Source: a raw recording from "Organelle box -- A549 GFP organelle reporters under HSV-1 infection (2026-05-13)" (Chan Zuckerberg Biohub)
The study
The archive films live A549 human lung adenocarcinoma cells, each well carrying one of eight GFP-tagged organelle markers, uninfected or given mCherry-tagged herpes simplex virus 1 (HSV-1) at MOI 3, on a spinning-disk confocal every 3 h.

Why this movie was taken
It is one of 16 infected fields with the RAB11A marker; 9 uninfected fields (well D5) are the control. Nobody chose it for what it shows, and fields of one well may overlap and are not independent replicates. Top left: GFP-RAB11A (recycling endosomes), a maximum projection that may not span the cells' whole depth. Top right: label-free phase, one plane. Bottom left: the virus's mCherry, which fills infected cells, one plane. Bottom right: Hoechst (DNA), one plane. There are 8 frames, at 0, 3, 6, 9, 12, 15, 18 and 21 h after virus was added; 0.352 µm per pixel. Contrast is fixed, with gamma 0.7 for fluorescence; the brightest parts can saturate. Bleaching, drift and focus are uncorrected. Cells can move, divide or detach unseen between frames.

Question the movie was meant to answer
Do the RAB11A signal, cell shape and nuclear DNA stain change over 21 h after HSV-1 is added, and how does any change relate to the virus's mCherry signal in each cell?

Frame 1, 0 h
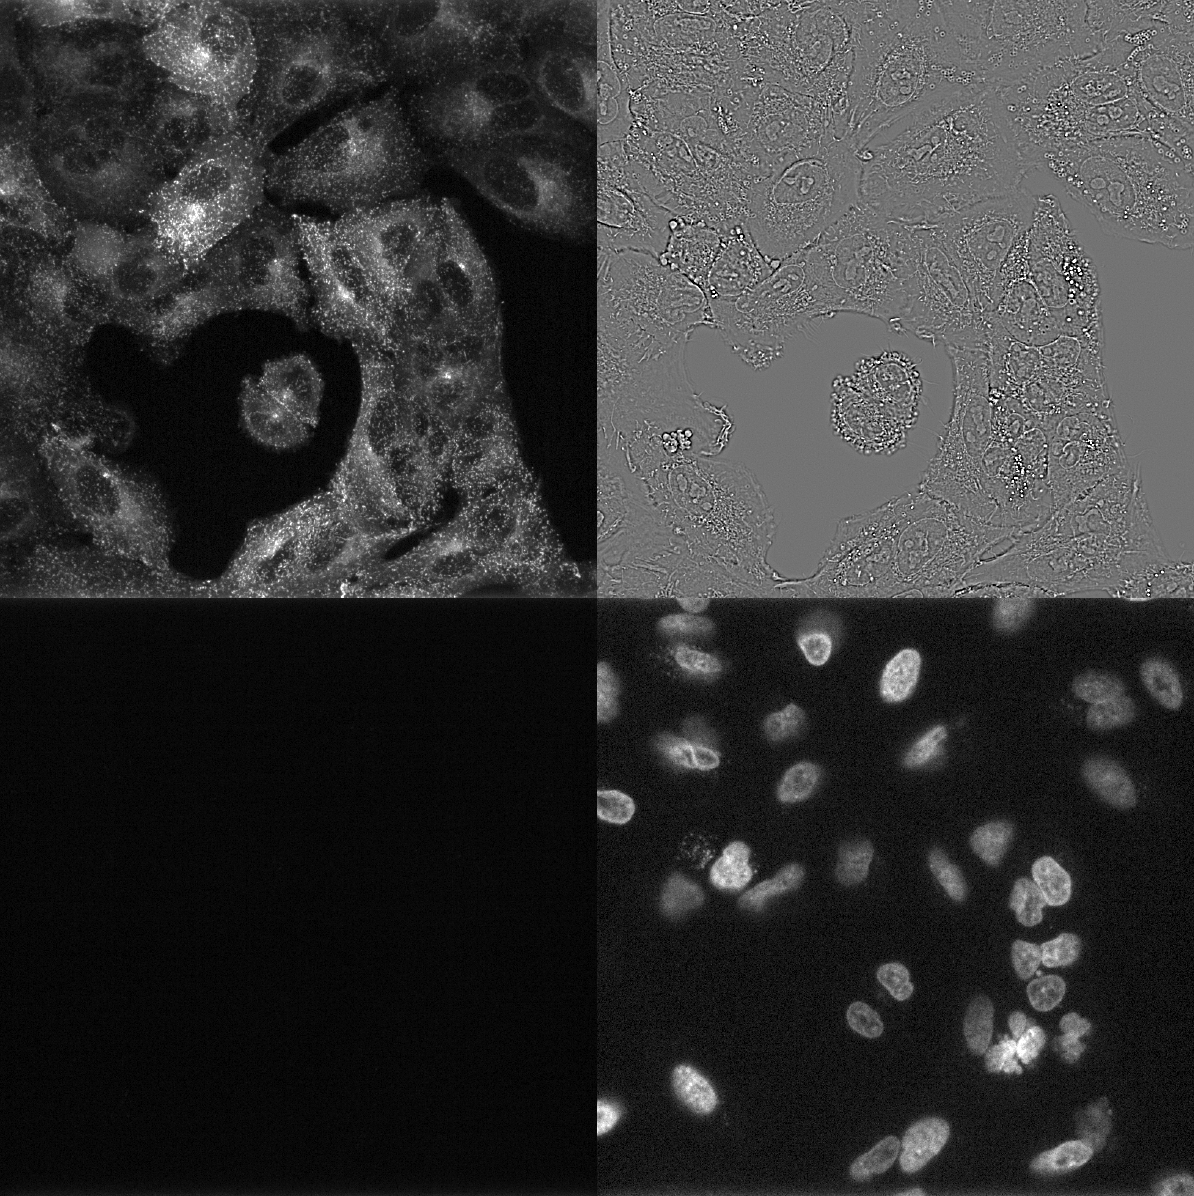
RAB11A is a small GTPase on recycling endosomes, which return internalised receptors and membrane to the cell surface. It usually cycles between peripheral carriers and a compartment near the centrosome. Here the A549 cells show that organisation: GFP-RAB11A marks scattered puncta, and in many cells a brighter cluster beside a dark nucleus. Its level differs widely between neighbours, so each cell is best compared with itself.

HSV-1 delivers its genome to the nucleus, replicates there, and sends capsids out to acquire their envelopes on cytoplasmic membranes. In other work, endocytic membranes contribute to that wrapping, and RAB11 depletion reduced virus yield. The experiment asks whether this compartment, cell shape and DNA change as each cell makes viral mCherry.

No cell has detectable mCherry yet, as expected before viral gene expression, so this is the baseline. Most cells are spread and adherent around an open gap, with smooth oval nuclei. The culture is not uniformly healthy, though: a few nuclei are already lobed or fragmented, and some cells are granular and refractile, so such features alone cannot later be credited to virus. A compact island in the gap holds two small nuclei, either a recently divided pair or one binucleate cell.

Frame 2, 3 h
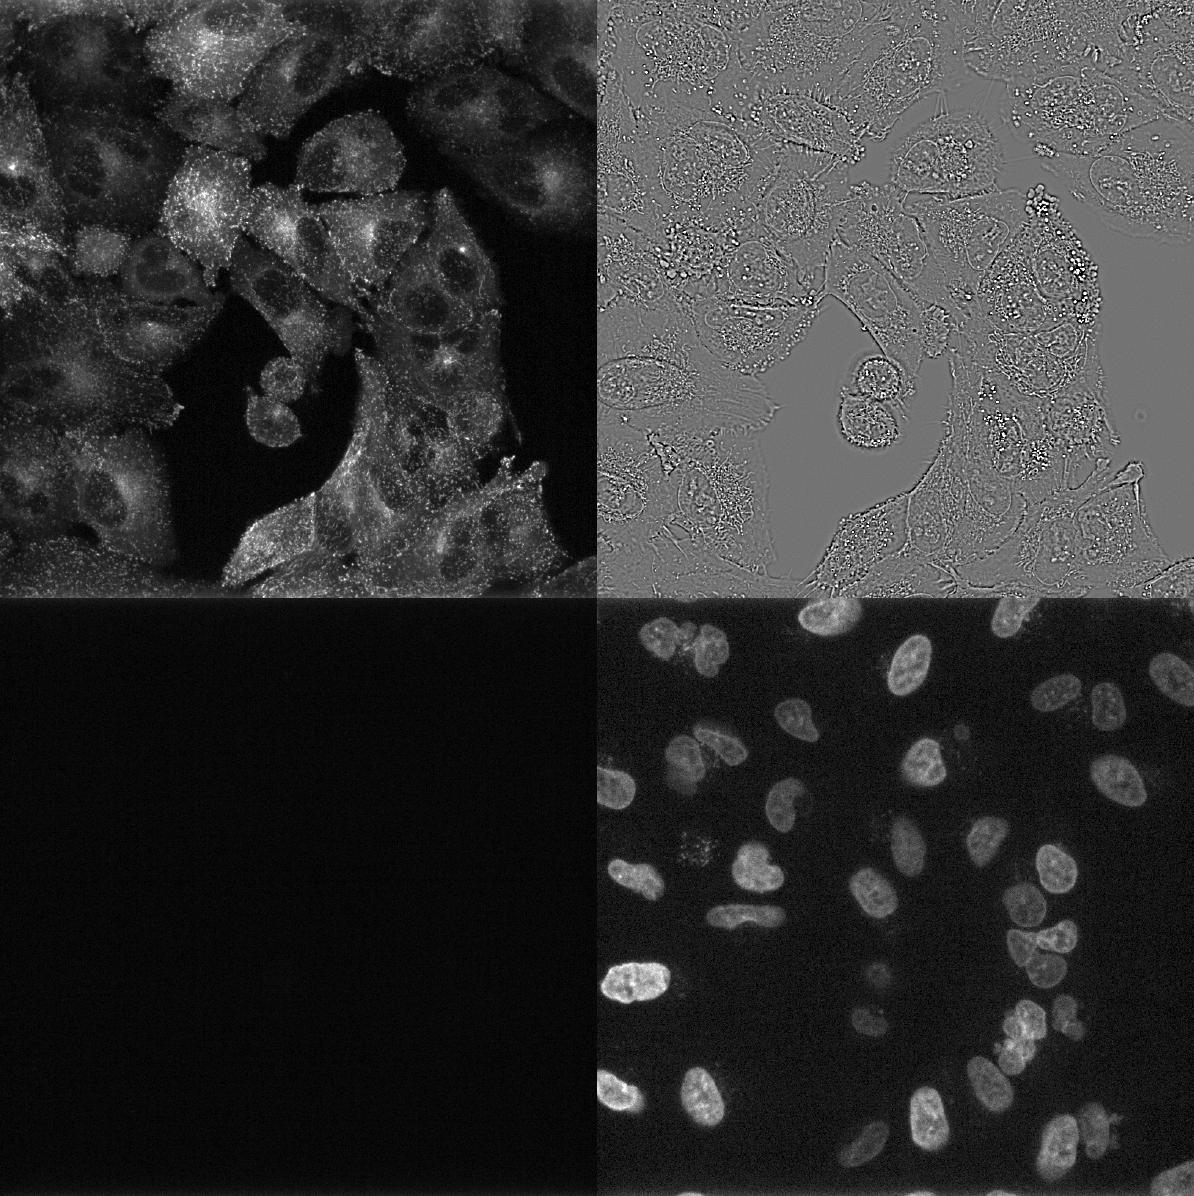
The infection still has no clear viral output: no cell is convincingly positive for mCherry at 3 h, although the upper of the two island cells may lie a trace above background. Virus may already have entered and begun early transcription, but fluorescent protein needs time to accumulate and mature, so this cannot tell infected from uninfected cells.

The epithelial sheet is nevertheless remodelling, without yet losing ground: cells still cover about 80% of the field. Cells above the gap shift and crawl into it, and one broad cell has contracted into a compact oval, leaving thin fibres at its margin where adhesions probably held during retraction. Ordinary A549 motility, handling or early virus effects could all do this.

The island has resolved into two touching round cells with one nucleus each, favouring a recently divided pair over one binucleate cell. Their fainter DNA probably reflects nuclei lying outside the focal plane. RAB11A remains in puncta and juxtanuclear clusters, with no consistent redistribution. The multilobed nuclei persist, so that abnormality has not led to rapid death.

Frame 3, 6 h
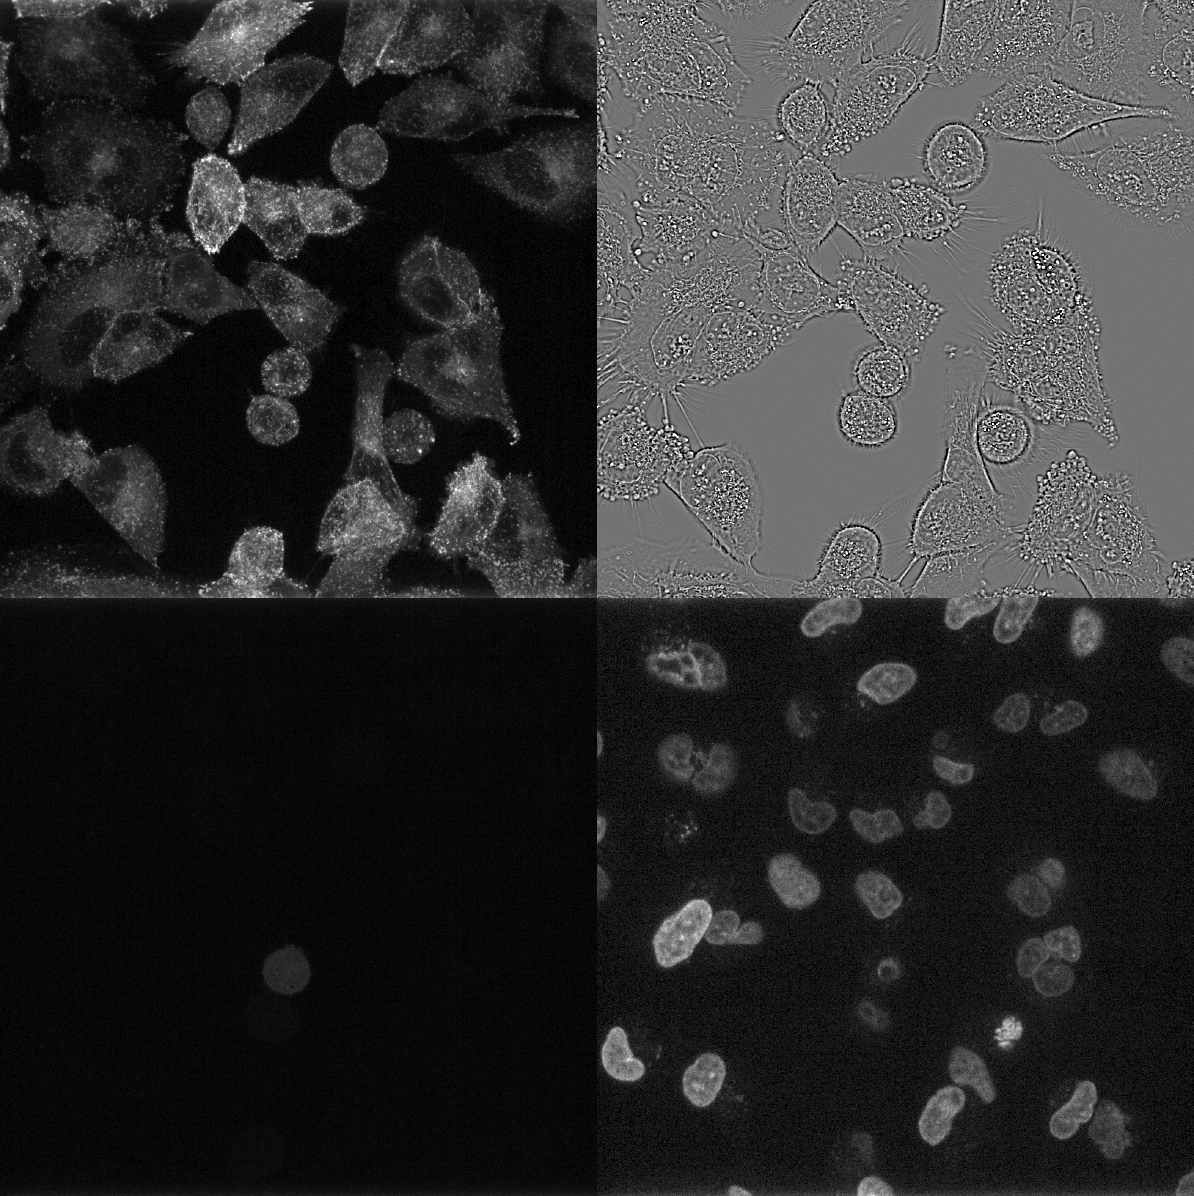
The first infected cells are now making enough viral protein to see: mCherry appears in the upper cell of the island, more faintly in its partner, and barely in a rounded cell at the lower edge. The brightest cell's DNA forms a ring around a dark centre. Chromatin has changed even where mCherry is undetectable: in a large binucleate cell at the upper left, one previously even nucleus now has several dark holes framed by bright DNA, while many nuclei in the same plane stay even. HSV-1 replication compartments push host chromatin outward like this in other cells (PMC6832731), so replication has probably begun there before its reporter is visible, though a single plane cannot prove it.

Most cells have pulled in, and the sheet now covers about 60% of the field instead of 80%, leaving narrower or round cells with retraction fibres. Three uninfected fields did not retract over the same interval, so imaging stress alone is unlikely. Infection acting on actin and adhesion fits better, but most contracting cells lack detectable mCherry and an effect of the inoculum remains possible.

The cell that probably held the multilobed nucleus has rounded with clumped, bright DNA. Its smooth outline favours mitosis over apoptosis. RAB11A remains punctate, and its denser signal in contracted cells may simply reflect their greater thickness.

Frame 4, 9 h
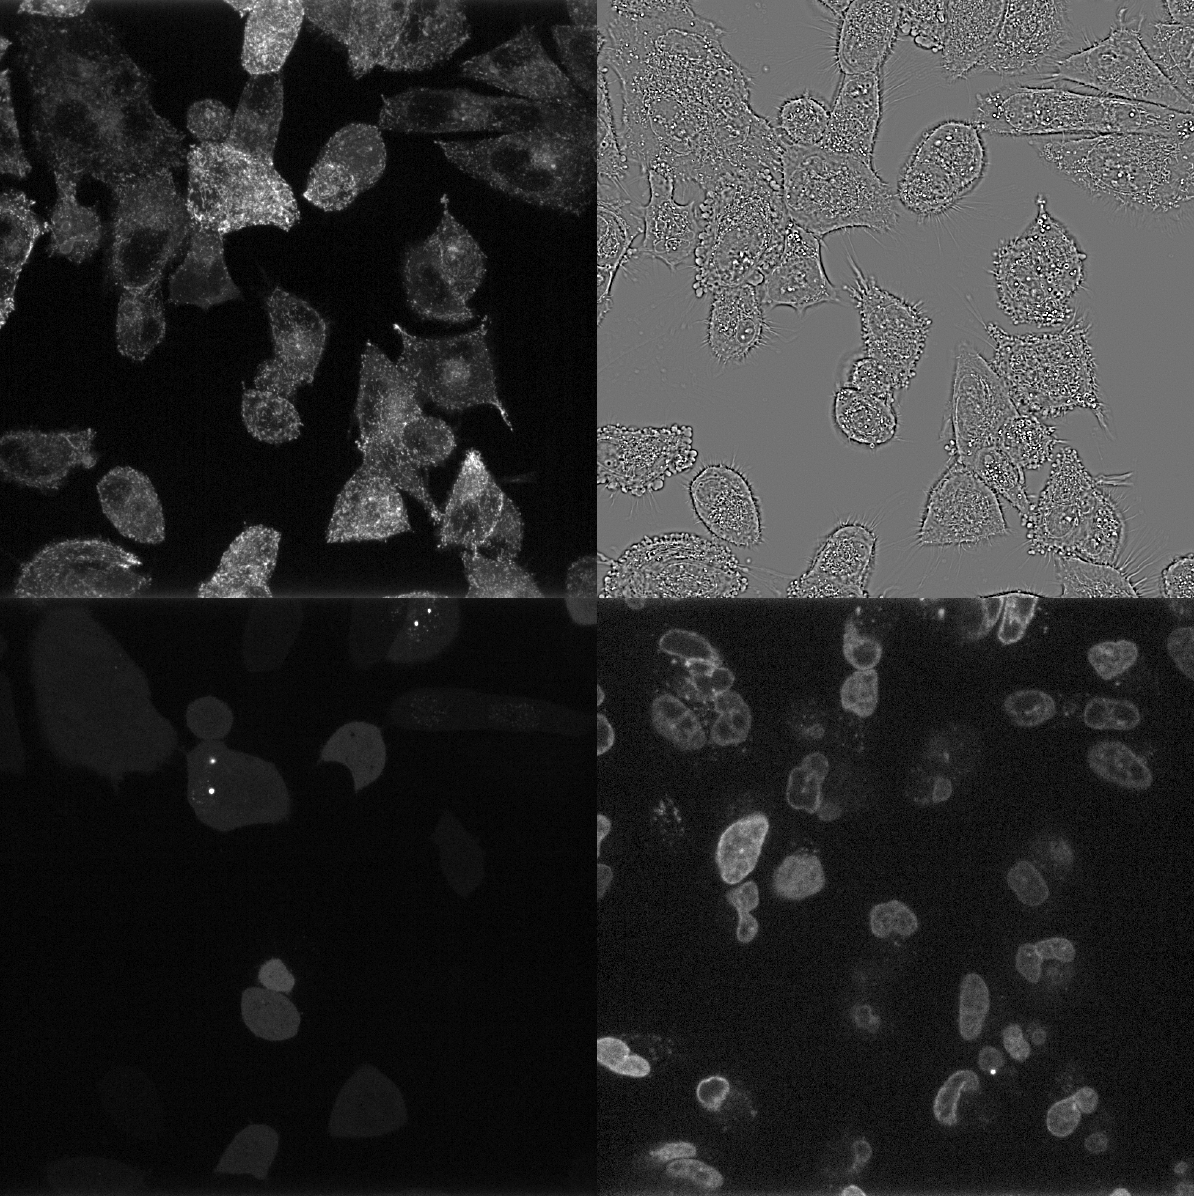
Viral gene expression is now spreading through the culture: both island cells are bright, and many cells negative at 6 h contain mCherry. Some contracted before it was detectable, favouring early infection as one cause of their retraction, especially as uninfected fields keep closing their gaps.

Host DNA reorganisation is spreading as well. More nuclei now have a DNA rim around a dim interior, including one in a cell with only faint mCherry. Across several oval nuclei this pattern better supports chromatin displacement by viral replication compartments. Bright mCherry foci overlie nuclei in two cells, perhaps viral protein accumulations.

At the upper left, two neighbouring cells that each held at least two nuclei at 6 h now form one continuous mCherry-filled area with their nuclei drawn together, and the border between them is no longer visible in RAB11A or phase. Virus-induced fusion is the best explanation, although overlapping cells could look similar.

The condensed chromosomes are gone, with several small, mCherry-negative nuclei nearby, suggesting mitotic exit, perhaps with faulty segregation. RAB11A remains punctate, without a shared redistribution among mCherry-positive cells.

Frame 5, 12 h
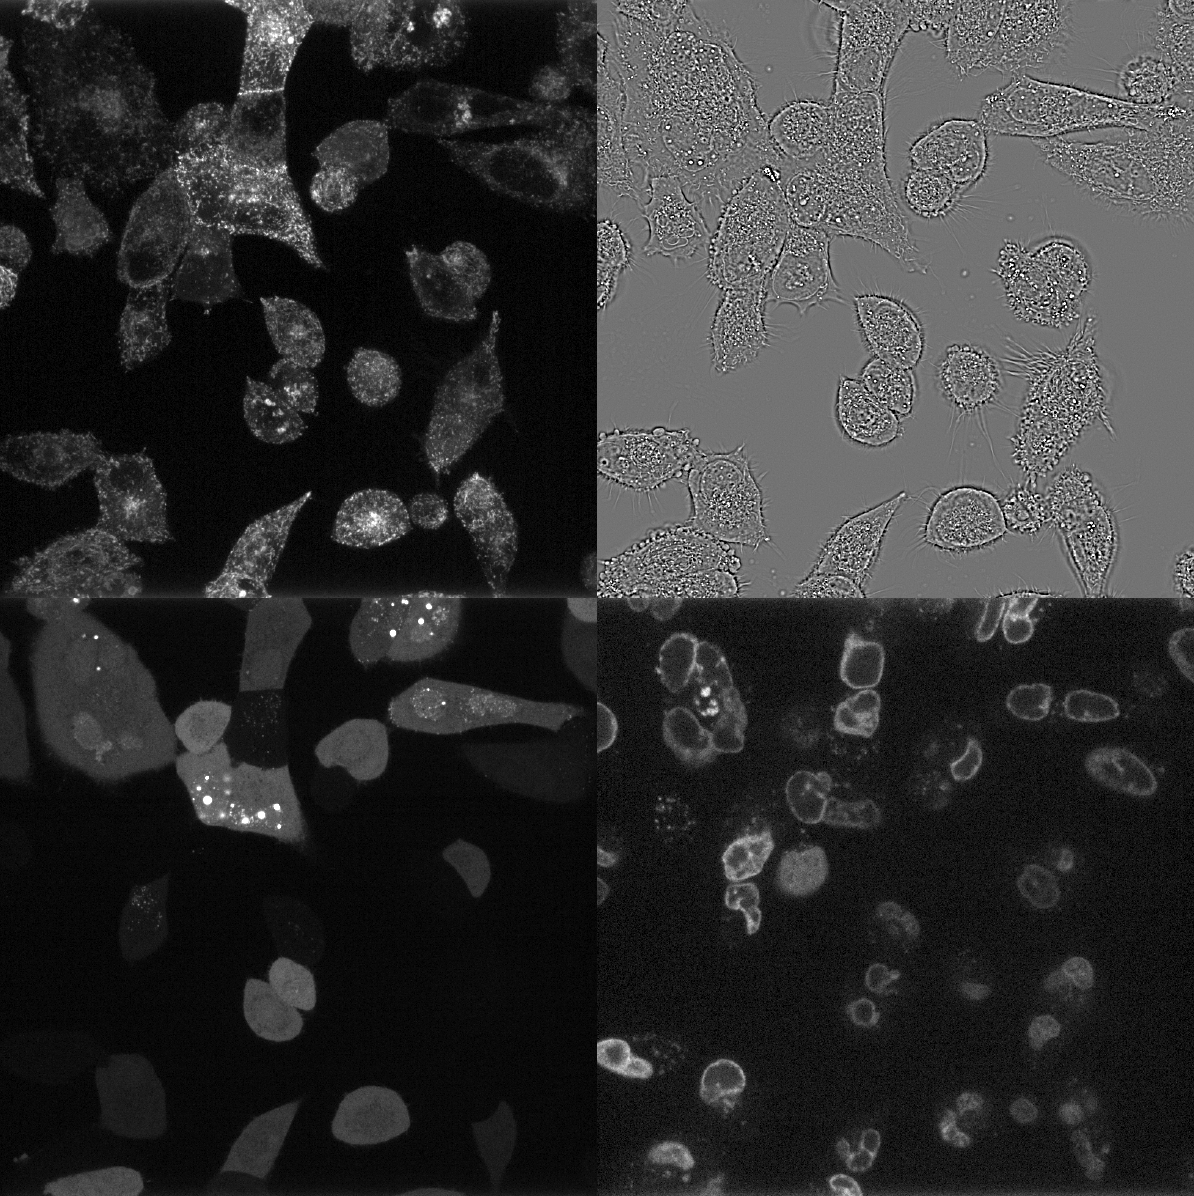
Viral expression has accelerated, and most cells in the field now contain mCherry. The long cell that was faint and speckled at 9 h is bright, with mCherry enriched over its two nuclei, whose DNA forms rims. In the large upper-left cell mass, nuclei with similarly dim interiors also concentrate mCherry, strengthening the case for replication compartments, and bright Hoechst spots have appeared between those nuclei. Two touching cells at the edge of the central group differ although mCherry is at most a trace in either: one keeps evenly stained DNA, while the other's has opened into dark holes inside a bright rim. The central cell's bright foci have risen from two to more than a dozen, the largest about 4 µm across. Nearly all lie within its two nuclear outlines, so they are probably nuclear accumulations of viral protein.

RAB11A now changes in some infected cells: the early-positive island pair has coarse patches, the long cell a compact mass between its nuclei, and two others starlike clusters. Clusters take up about twice the share of cell area they did at 9 h, a rise not seen in uninfected fields. Virus-altered trafficking could cause this, but rounding or normal centrosomal clustering could too.

Nuclei in the upper-left mass still share continuous mCherry, favouring fusion, while sharp mCherry steps elsewhere show that touching cells remain separate.

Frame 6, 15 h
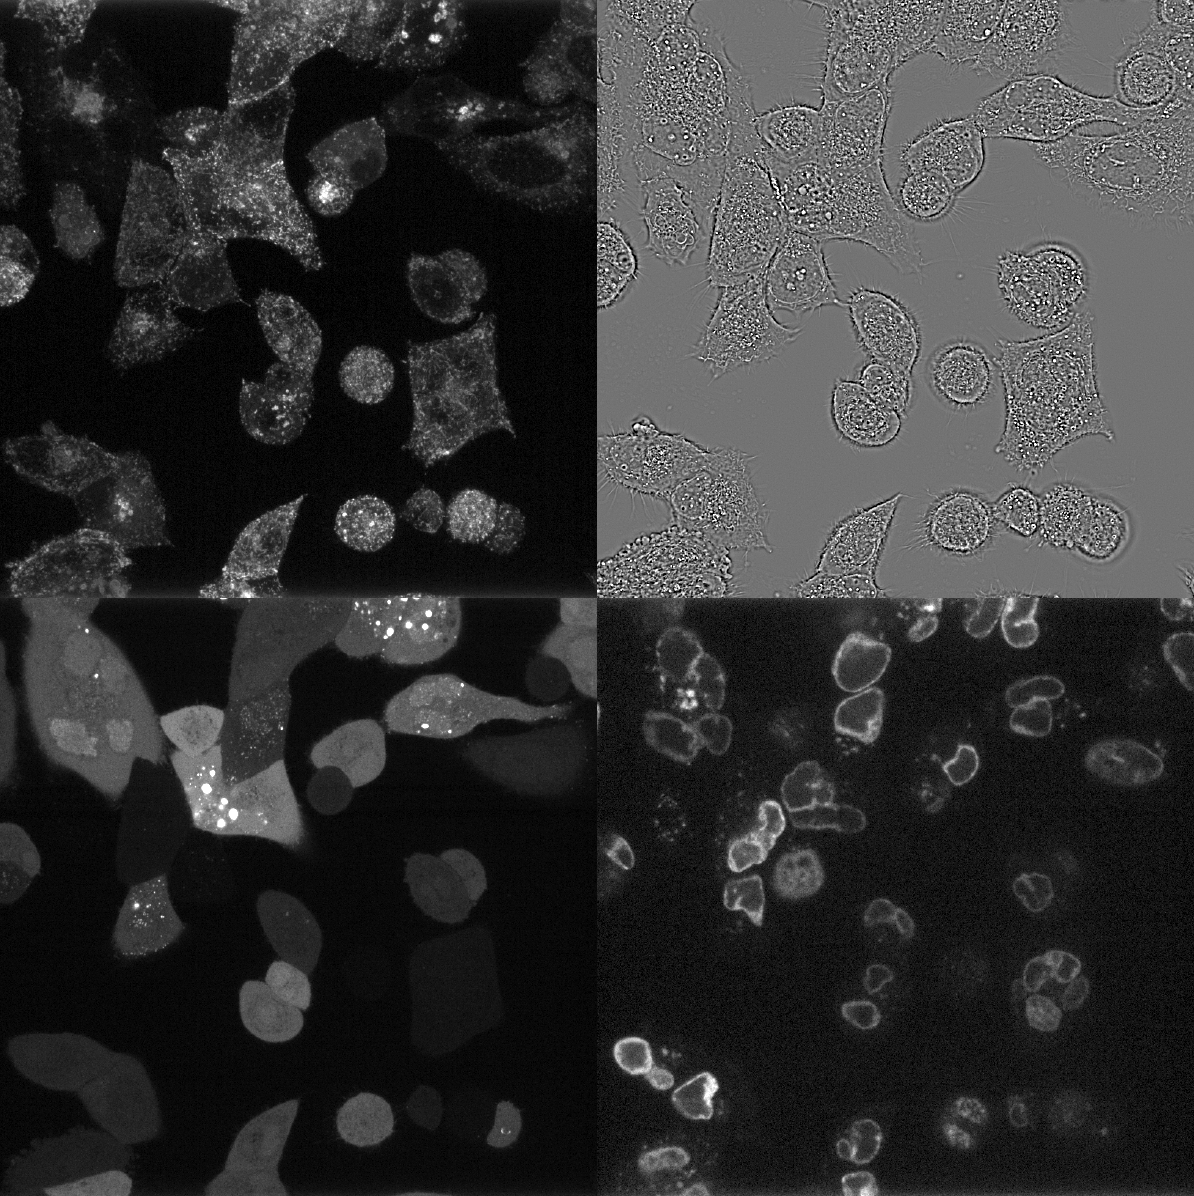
Infection is still advancing cell by cell, and nearly every cell now has some mCherry. Cells dark at 12 h are faintly positive, from delayed first infections or possibly a second round of spread. The central-group cell whose DNA was even at 12 h is now barely positive with mottled chromatin, so reorganisation can begin while mCherry is very low. A previously dim, speckled cell of the same group has brightened and enriches mCherry over its nucleus, as the long cell did earlier.

The long cell has contracted into a thick body with a thin tail, drawing its nuclei together. Cell shape does not simply follow mCherry: one very dim cell near the lower edge has rounded, while another, multinucleate and faintly positive, has spread from about 940 to 1,400 µm².

RAB11A takes different courses. One starlike cluster became coarse patches, while another gave way to scattered puncta as its cell rounded, so geometry probably contributes. The upper-left mass now has one compact cluster among its nuclei, compatible with pooled centrosomes in a fused cell, though not proof. The most intense cluster forms in a round cell beside the central group whose mCherry is still weak, so strong clustering does not require strong mCherry.

